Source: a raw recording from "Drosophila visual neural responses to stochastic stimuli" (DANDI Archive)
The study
The authors image neurons of the motion-detection circuit in the optic lobe of living fruit flies during visual stimulation. They alter ion channel expression in single cell types to ask how the timing of excitatory and inhibitory inputs to the direction-selective T4 and T5 cells affects speed tuning.

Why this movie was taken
It is one of many recordings, made to measure visual responses of individual cell types with and without manipulation; nobody chose it for what it shows. This is a control female fly, no manipulation listed (Mi1_GC6f). Mi1 neurons, which excite T4, express the calcium indicator GCaMP6f (brighter when calcium rises). One panel, grey-scale two-photon fluorescence, 930 nm excitation. The clip lasts 59.69 s (195 frames, each the average of 4 raw frames, about 0.31 s apart, using the stated 13 Hz; the series header's 3 Hz is taken as an error). It covers raw frames 6765-7544 of 11368. Averaging blurs fast changes. Stored frames appear already motion-corrected, so jumps or black margins may remain; 1 px smoothing, fixed contrast, enlarged 2x, bleaching uncorrected. Stripes or uniform flicker are probably stray stimulus light. The stimulus and its times, the scale and the orientation are not recorded, and no structure is labelled.

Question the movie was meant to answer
Does calcium fluorescence in Mi1 neurons of a control fly change over time during the visual-stimulus session, and if so, where and how fast?

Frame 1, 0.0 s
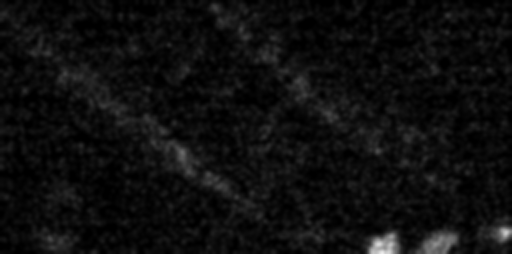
Mi1 neurons carry the brightness-increase (ON) signal through the fly's medulla. From other work, each visual column holds one Mi1, whose cell body sits in the outer cortex and whose neurite runs inward, branching in layers M1, M5 and M9-10. Photoreceptors drive L1, which releases glutamate and inhibits Mi1; when light rises, L1 release falls, Mi1 depolarises and calcium enters. Mi1 then releases acetylcholine onto T4 dendrites in M10, where its timing relative to slower and inhibitory inputs helps make T4 direction-selective. GCaMP6f reports that calcium step in a control fly, giving the normal response against which channel manipulations can be compared.

At this moment Mi1 calcium appears low. GCaMP6f fluorescence barely rises above noise in two roughly parallel, patchy bands, probably two of the layers where neighbouring Mi1 arbors line up column by column; which layers they are cannot be settled without orientation. Faint strands between the bands may be connecting neurites. The much brighter compact bodies, which the edge of the imaged field cuts through, could be somata, which often hold plenty of indicator, but could also be other labelled or autofluorescent structures. Their brightness alone does not show activity, and one frame cannot separate resting calcium from indicator level.

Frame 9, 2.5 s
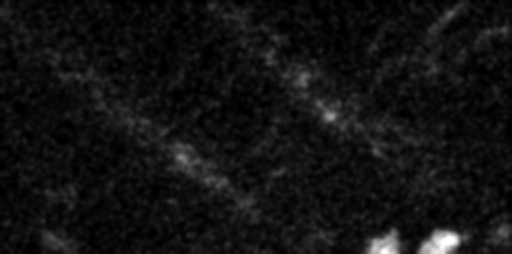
Calcium is probably rising in a small group of neighbouring Mi1 columns. Over about 0.6 s up to 2.5 s, two adjacent patches in the second band, the one nearer the bright bodies, brighten, the lower one to about twice its resting level. The first band's main patch gains more modestly, by roughly a quarter. A depolarised Mi1 would be expected to raise calcium in several of its layers at once, and this local gain in both bands fits that.

Thin neurites beyond the second band, running across the layers, brighten from 2.2 s together with one of the large compact bodies, which doubles in signal and may be a soma. These neurites are already faintly present at rest in the first second and a half, so they gain brightness rather than enter from another depth. The rest of each band and the neighbouring body change little, and the structures keep their positions. A shift in depth should have altered those as well, although a small one cannot be ruled out. What drove the rise is unknown, because stimulus times are missing.

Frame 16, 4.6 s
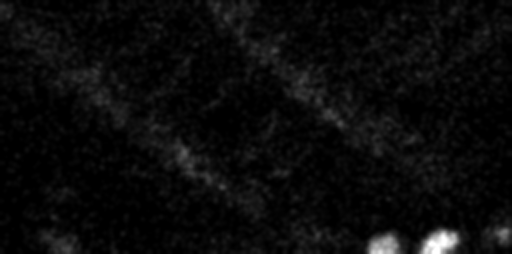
The calcium episode in this group of Mi1 columns lasts about two seconds and then ends. The second band's lower patch and the outer neurites stay high from 2.5 to 4.0 s, with a second peak near 3.7 s, and return to rest by 4.6 s. The first band's main patch falls at the same moment. Two peaks suggest either two closely spaced depolarisations or one uneven, prolonged one.

The large compact body that brightened with them decays much more slowly: it is still bright at 4.6 s, when the neurites are already back at rest. That is what calcium handling would predict, since a large cell body clears calcium more slowly than a thin neurite, whereas refocusing should dim neighbouring structures together. The body's outline stays almost the same and its brightest part saturates, so its apparent enlargement is mostly a gain in signal. Frame-to-frame changes in the outermost body and in the bands' far ends stay within noise and do not track the episode. A column-local rise in Mi1 calcium is therefore the better reading, though not proof of a visual response.

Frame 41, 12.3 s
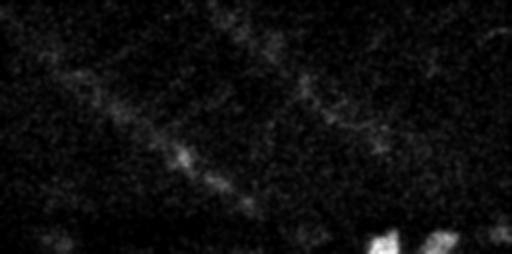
Mi1 arbors in the first band gain signal slowly, while the columns active at 2-4 s stay mostly quiet. The main patch and its neighbour are lowest around 5 s and climb over about six seconds, the main patch by roughly half by 12.3 s. One large compact body rises on a similar course, reaching a plateau near 11 s. A gradual increase in resting calcium in a few columns could do this, but so could a slow drift in focus, and at this pace the two cannot be separated. The far part of the first band and the whole second band do not follow.

The other large body has a different history. It finishes its slow decay by 5.8 s, brightens again briefly at about 6.8 s with a faint gain in the curved outer neurite, and then settles. This small event leaves the other neurites and both bands nearly unchanged, so it may belong to one cell. No rhythm appears, and averaging of raw frames could hide fast responses.

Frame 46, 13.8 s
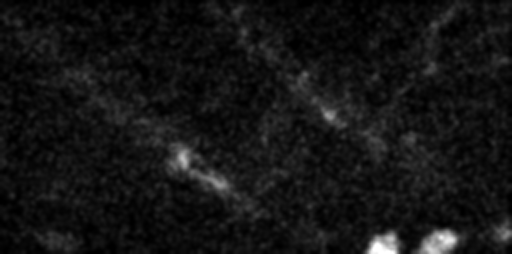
Mi1 calcium probably rises in sequence across neighbouring columns. In the first band the main patch and its neighbour jump at 13.2 s from a small dip at 12.9 s and keep climbing to 13.8 s, when both reach about one and a half times their level at the start of this interval. At 13.2 s the outer neurites and the second band's lower patch are still at rest; they brighten only at 13.8 s, together with one large compact body.

A delay of about 0.6 s is easier to explain by different cells being depolarised in turn than by one movement of the tissue, which would change them together. A stimulus passing across the receptive fields of adjacent columns could do this, but that is a guess. The active pair looks like a more continuous process because it now stands above the noise; the unaffected far parts of both bands hold their average level. The second band's lower patch and the outer neurites rise together as they did at 2.5 s, which suggests that they belong to the same cell or to cells driven together.

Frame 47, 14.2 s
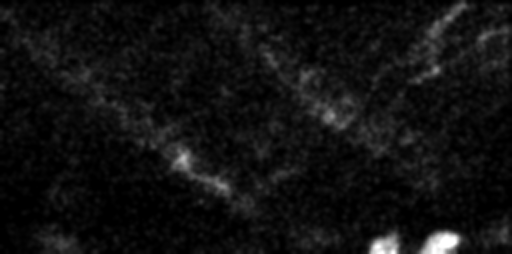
Calcium in the outer neurites probably reaches a peak as the first band's arbors begin to recover. Within about 0.3 s the kinked neurite beyond the second band nearly doubles its signal and the curved one beside it does the same, so their full length and a small swelling stand out. Both lie faintly in this plane at rest, which makes a calcium rise a simpler explanation than new branches sliding into focus. They may be neurites linking Mi1 layers or leading to somata, though their identity is unproven.

The second band's lower patch stays near its maximum, and one large compact body brightens further, while its neighbour falls only slightly and keeps its outline. In the first band the main patch and its neighbour already dim. The neurites and arbors therefore peak about 0.3 s apart instead of changing as one sheet. GCaMP6f can rise this fast, and different columns reaching their peaks at different times would produce the order seen. Whether light drove it cannot be told.

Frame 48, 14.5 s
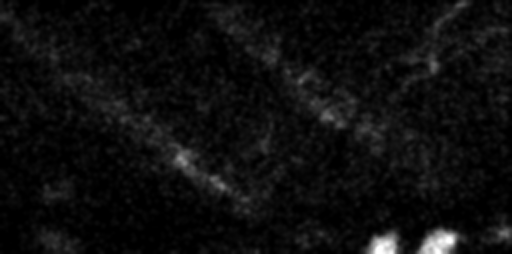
The active Mi1 columns are probably clearing calcium. Within about 0.3 s the kinked and curved neurites lose roughly half of their gain, the second band's lower patch loses nearly half, and the first band's main patch and neighbour fall back toward the levels they had before the event. GCaMP6f in other neurons decays over a few hundred milliseconds, so this speed suits the end of a short depolarisation.

The large compact body that brightened with them hardly dims in the same interval. A structure with more volume per membrane would be expected to lag in this way if it is a soma, whereas a simple shift out of focus should have dimmed it with the nearby neurites. The swelling on the kinked neurite remains the brightest point because it started brightest. Thin branches near it look broken or redirected mainly because their signal is approaching noise. The far parts of the two bands keep their average level, so the event stays local to a few columns.

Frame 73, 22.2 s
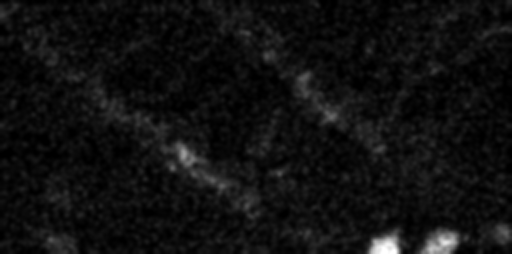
The same Mi1 columns are probably active twice more in this interval, with a real quiet period between. After falling to near rest by 15.7 s, both outer neurites, the second band's two patches and one large compact body brighten together at 16.0-16.9 s, then return to rest by about 18 s, the body last. The first band's main patch gains little at first and peaks at 16.9 s, so the layers do not simply copy one another. From 18.5 to 21.2 s the group stays at its resting level. Its neurites can still be made out faintly when this period is taken as a whole, so they have lost signal, not left the plane.

At 21.8 s the first band's main patch begins to rise alone, and by 22.2 s the second band's patches, the outer neurites and the compact body start to follow. This repeats the order seen at 13.2-13.8 s, with a delay of about 0.3 s. Neighbouring columns depolarised in turn would explain it, although cells with different kinetics would too.

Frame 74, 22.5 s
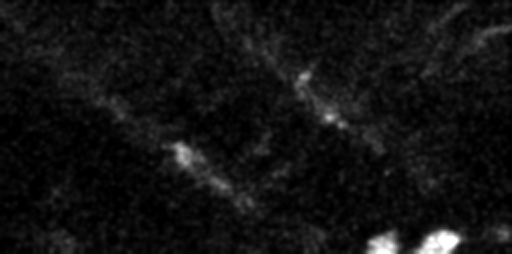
Mi1 calcium probably reaches a shared peak in both bands, one of the clearest responses of this group of columns so far. Within about 0.3 s the first band's main patch rises by a further quarter or so to its highest level yet, and the second band's two patches gain about half again, sharpening into bright points. The curved and kinked neurites and one large compact body rise in the same step, while the neighbouring body stays level and the bands' far parts show no sustained gain.

Calcium entering a depolarised Mi1 would be expected in several of its layers together, so the simultaneous peak fits one or a few active columns better than movement, which would not spare the structures around them. The bright points lie where faint points are seen at rest; they may be varicosities, where calcium entry would promote acetylcholine release. The curved neurite is now as bright as at 14.2 s but the kinked one is only half as bright, so the cells in this group do not take part equally each time.

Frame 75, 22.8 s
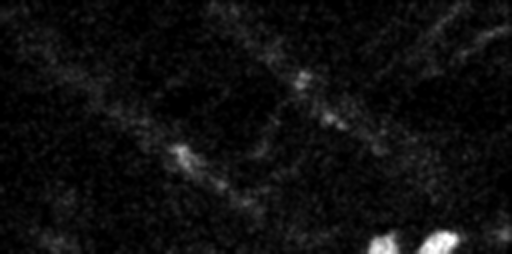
The active Mi1 arbors begin to lose calcium within about 0.3 s of their shared peak. The second band's lower point loses about half of its gain and its upper point less, the curved neurite falls by a similar share, and the first band's main patch dims modestly. The kinked neurite is almost unchanged, and one large compact body dims only slightly. Different structures leaving the peak at different rates fit calcium clearing from separate cells or compartments, and the bright points do not move.

Between the bands, a faint strand now reaches toward the second band. It may be part of a Mi1 trunk joining two layers of one column, seen more easily while it still holds some extra calcium, though in a single frame its continuity is close to noise. The far parts of both bands stay near rest. The event therefore remains confined to a few neighbouring columns, and 0.3 s of decline is too short to tell whether the depolarisation has ended.

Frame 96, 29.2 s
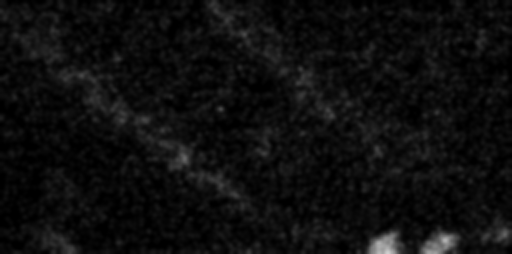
One labelled cell probably becomes active on its own after the shared episode ends. The group first shows a second, smaller peak at 23.4 s in the first band's main patch, the second band's points, the outer neurites and one large compact body, then falls to near rest by 24.9 s, with the body slower.

At 25.8 s the curved neurite and that compact body brighten together, the body to its highest level so far. The kinked neurite beside them and the arbors of both bands gain only slightly. A shift in depth should have brought back the kinked neurite as at 14.2 s, so calcium in a single cell is the better explanation. It also suggests that the curved neurite and the body belong to the same neuron, although no continuous process joins them in view.

The neurite falls to half within about 0.4 s, while the body takes about a second and is back at rest near 28 s. Slower clearance from a soma-sized volume would explain the difference. From 28 to 29.2 s the group is quiet.

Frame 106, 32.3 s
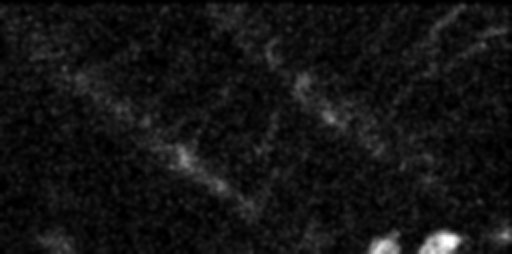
Calcium probably rises again across the same Mi1 columns after about four quiet seconds. From 29.2 to 31.7 s both bands, the outer neurites and the compact bodies stay at rest. At 32.0 s the first band's main patch jumps by about half while the second band and the kinked neurite have barely changed. By 32.3 s the second band's two patches, both outer neurites and one large compact body have risen clearly, and the main patch has climbed a little further.

The leading main patch repeats the order of the rises at 13.2 and 21.8 s. Adjacent columns reached in turn by a stimulus could produce it, as could cells of one group that differ in gain or speed, and without stimulus times these remain guesses. The far part of the first band holds its average level and the neighbouring large body does not grow. A thin dark margin shows that this frame was shifted by about a pixel during alignment; such a sideways step would not double the signal of chosen neurites.

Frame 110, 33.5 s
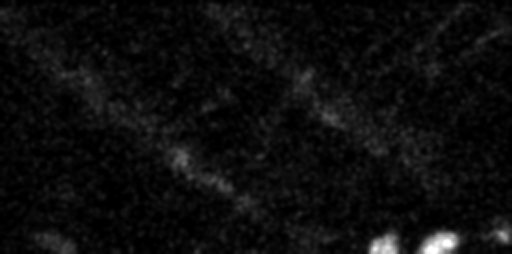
The Mi1 columns probably pass through the peak of a short calcium event and recover. At 32.6 s both outer neurites reach roughly the brightness they had at 14.2 s, the second band's two points are about as bright as at 22.5 s, and the first band's main patch is also high. Within 0.3 s the points and neurites lose half or more of their gain, and by 33.5 s they are near rest, with the main patch close behind.

A rise and fall over about a second suits GCaMP6f reporting one brief depolarisation. One large compact body peaks with the neurites but is still at about two-thirds of its gain at 33.5 s, the same slow decay as before, as expected if it is a soma. Its neighbour and the bands' far parts show no matching rise. The same points brighten in each event, which suggests fixed, indicator-rich varicosities on the same few cells. Recurrence shows that these cells are repeatedly active, but without stimulus times it cannot be tied to vision.

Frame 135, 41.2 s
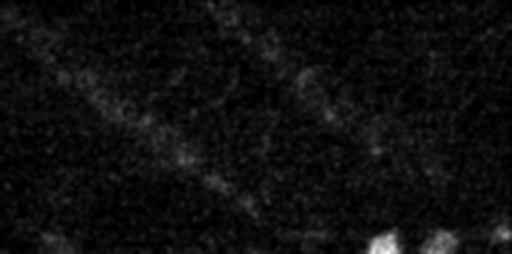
The active Mi1 columns return to rest and stay mostly quiet for about six seconds. One large compact body finishes its slow decay by about 35.7 s, well after the outer neurites and the second band's points have faded. Its neighbour keeps its brightness and the bands' far parts hold steady, so the loss is confined to the structures that had been active.

One small exception comes at 36.6 s, when the first band's main patch, the second band's lower point and that compact body rise slightly together for about one frame, while the outer neurites barely change. A weak calcium event in part of the group could do this, but it is close to noise. The main patch otherwise flickers without a rhythm.

The outer neurites seem absent in single frames from 36 to 41.2 s, yet faintly keep their shape and place when the whole interval is considered. They are therefore dim and still in the plane. A quiet period with the anatomy unchanged supports reading the earlier bright episodes as rises in Mi1 calcium.

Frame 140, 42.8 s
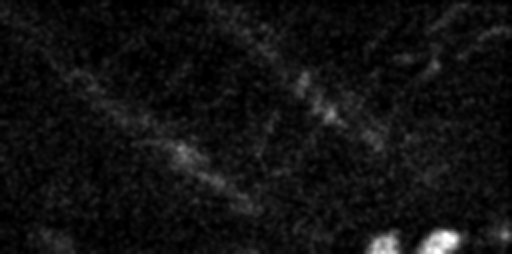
The same group of Mi1 columns probably becomes active again, this time led by the second band. Both bands are near rest until 42.2 s. At 42.5 s the second band's lower point and one large compact body rise by about a third, while the outer neurites and the first band's main patch have only begun to change. By 42.8 s the kinked and curved neurites stand out, the second band's points are brighter, and the compact body has doubled from rest.

The first band's main patch gains only about a quarter, less than in the event at 32.6 s, and it does not lead as it did at 13.2, 21.8 and 32.0 s. The active cells are therefore not recruited in a fixed order or strength, as would be expected if neighbouring columns receive partly different input; this is still a guess. The neighbouring large body holds its signal and size, and the far part of each band shows no lasting change. A column-local calcium rise explains this selectivity better than refocusing.

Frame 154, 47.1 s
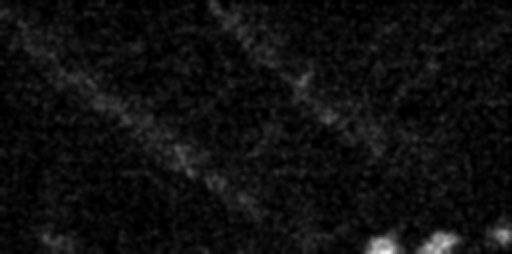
This calcium episode fades slowly and unevenly, over about three to four seconds, instead of the second or so taken after 32.6 s. The kinked neurite and the large compact body peak at 43.1 s and the second band's lower point at 43.4 s. All three then decline in steps, with small renewed rises near 44.3 s in the body and at 45.8 s in both neurites and the body, before settling by about 47 s. Repeated weaker depolarisations of the same cells, or one prolonged one, would give this shape.

The first band's main patch is already near rest by 43.7 s and shares little in the later rises, so activity persists mainly in the second band and the outer neurites. At 44.3 s a faint strand seems to run from the outer edge almost to that band. It follows a neurite that lies there at rest, which supports the idea that cells branching in the band send processes outward, perhaps as Mi1 trunks. The unaffected far arbors again suggest local calcium change, not movement or bleaching.

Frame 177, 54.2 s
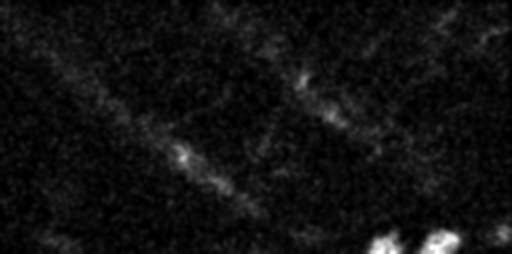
Mi1 calcium probably rises again in sequence, from the first band outward. After several quiet seconds the first band's main patch and neighbour climb slightly from 50.5 s and more clearly at 52.0 s, while the second band and outer neurites are at rest. At 52.6 s the main patch is about half above its level at 51.7 s, and the second band's upper point brightens with its lower point. The outer neurites and one large compact body follow mainly from 53.2 to 54.2 s, when nearly the whole active group is bright.

A sequence lasting over a second is hard to explain by one shift in depth. Neighbouring columns could be depolarised in turn, but the slow start could also include a little focus drift. The neurite gains are smaller than at 32.6 s. A faint strand between the bands, perhaps a Mi1 trunk, also brightens.

Separately, the outermost compact body flashes at 48.3-48.9 s while the rest stays quiet. It is cut by the field edge and the tissue may have shifted slightly, so this is not clear calcium.

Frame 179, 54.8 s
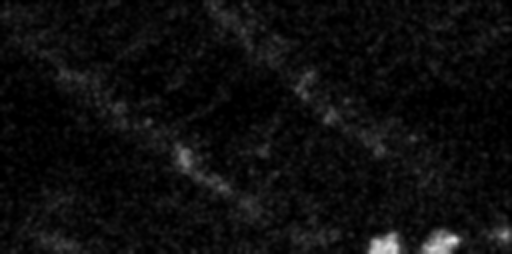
The active Mi1 columns probably lose calcium within about 0.6 s. The first band's main patch drops within 0.3 s to near the level it had before this rise, while the second band's lower point and the kinked neurite hold most of their gain until 54.5 s and return near rest by 54.8 s. The upper point and the curved neurite fall more evenly. Layers that had brightened in sequence thus also dim in sequence, first band first, as calcium clearing from different columns would predict.

The large compact body loses only about half of its gain by 54.8 s, again trailing the neurites, and its neighbour remains level. Such unequal decay argues against the whole tissue slipping out of focus. The faint strand between the bands, perhaps a Mi1 trunk, fades to a point as its signal approaches noise. The far parts of the bands vary only within noise. The event seems to end here, but whether a stimulus ended at the same time is not recorded.

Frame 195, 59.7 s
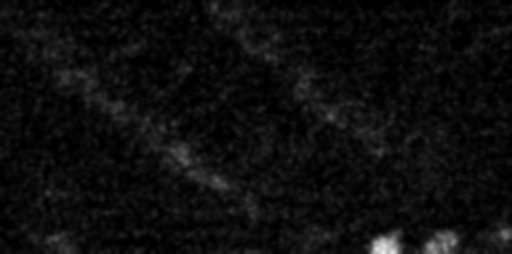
The Mi1 columns that were active at 54.2 s stay near rest for the last five seconds, apart from a modest, slow gain in the first band. Its main patch and neighbour are slightly raised at about 56.5-58.5 s, then fall by 59.1 s. The second band and outer neurites do not follow. Low-level calcium in these two columns or slight focus drift could explain this.

The large compact body that follows the neurites finishes its decay by about 57.8 s. The outermost body flashes briefly at 59.1-59.4 s, but it is cut by the field edge and the tissue may have moved slightly, so calcium cannot be claimed there.

Over the whole movie, a small group of Mi1 columns probably shows repeated calcium events lasting about one to four seconds, while the arbors around them stay near rest. The anatomy keeps its place, and different structures rise and decay at different times, which movement alone explains poorly. A pure depth artefact cannot be fully excluded without a reference dye, and no event can be tied to the stimulus.

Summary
Mi1 neurons carry brightness-increase signals through the columns of the medulla. From other work, light reduces L1's glutamate release, Mi1 depolarises, and its acetylcholine excites T4. Here GCaMP6f fills two patchy bands, probably Mi1 arbor layers, joined by regularly spaced trunks, with compact bodies at the field edge that may be somata.

The arbors begin dim. A small group of neighbouring columns then brightens repeatedly, at about 2.2-4.3, 13.2-14.5, 16.0-17.2, 21.8-24.3, 32.0-33.2, 42.5-46 and 52.0-54.5 s. The first band's main patch, two points in the second band, two outer neurites and one compact body take part, in varying order and strength. At 25.8 s the curved neurite and that body brighten almost alone. Between events the same structures stay in place at low signal, and the bands' far parts remain near rest throughout. By 59.7 s the group is quiet again.

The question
Probably yes: Mi1 calcium fluorescence changes, but in a few columns. Neurites and arbor points rise over about 0.3-0.6 s and usually fall within about a second, while the compact body takes one to three seconds. Several observations favour calcium over movement. The neurites keep their shape at rest, no sideways shift accompanies the events, nearby trunks and arbors do not change, and structures that respond together decay at different rates. In another control fly's recording, one column's trunk and both its arbors also brighten together for seconds while distant columns do not. A small change in depth could still add to the signal, and slow first-band changes (5-12 s and after 50 s) are less certain. Without stimulus times, nothing can be tied to vision.

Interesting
1. The first band's main patch rises about 0.3-0.6 s before the outer neurites at 13.2, 21.8 and 32.0 s, but not at 42.5 s. A stimulus crossing neighbouring receptive fields could do this, as could cells of different speed. My confidence in the order is fair, in the cause low. Mapping each column's receptive field with timed bars would test it.

2. The curved neurite and one compact body brighten together, most clearly at 25.8 s, and the body decays more slowly. They may be one neuron, with its soma clearing calcium slowly; I am moderately confident. The body's place is unproven as a Mi1 soma position. Labelling single cells and tracing them through a depth stack would settle it.

3. The same points in the second band brighten in most events. They may be indicator-rich varicosities where Mi1 releases transmitter. I am confident that their positions are fixed, less so of their identity. A presynaptic marker such as Brp-short would test it, and a calcium-insensitive red marker would show how much of each rise is movement.

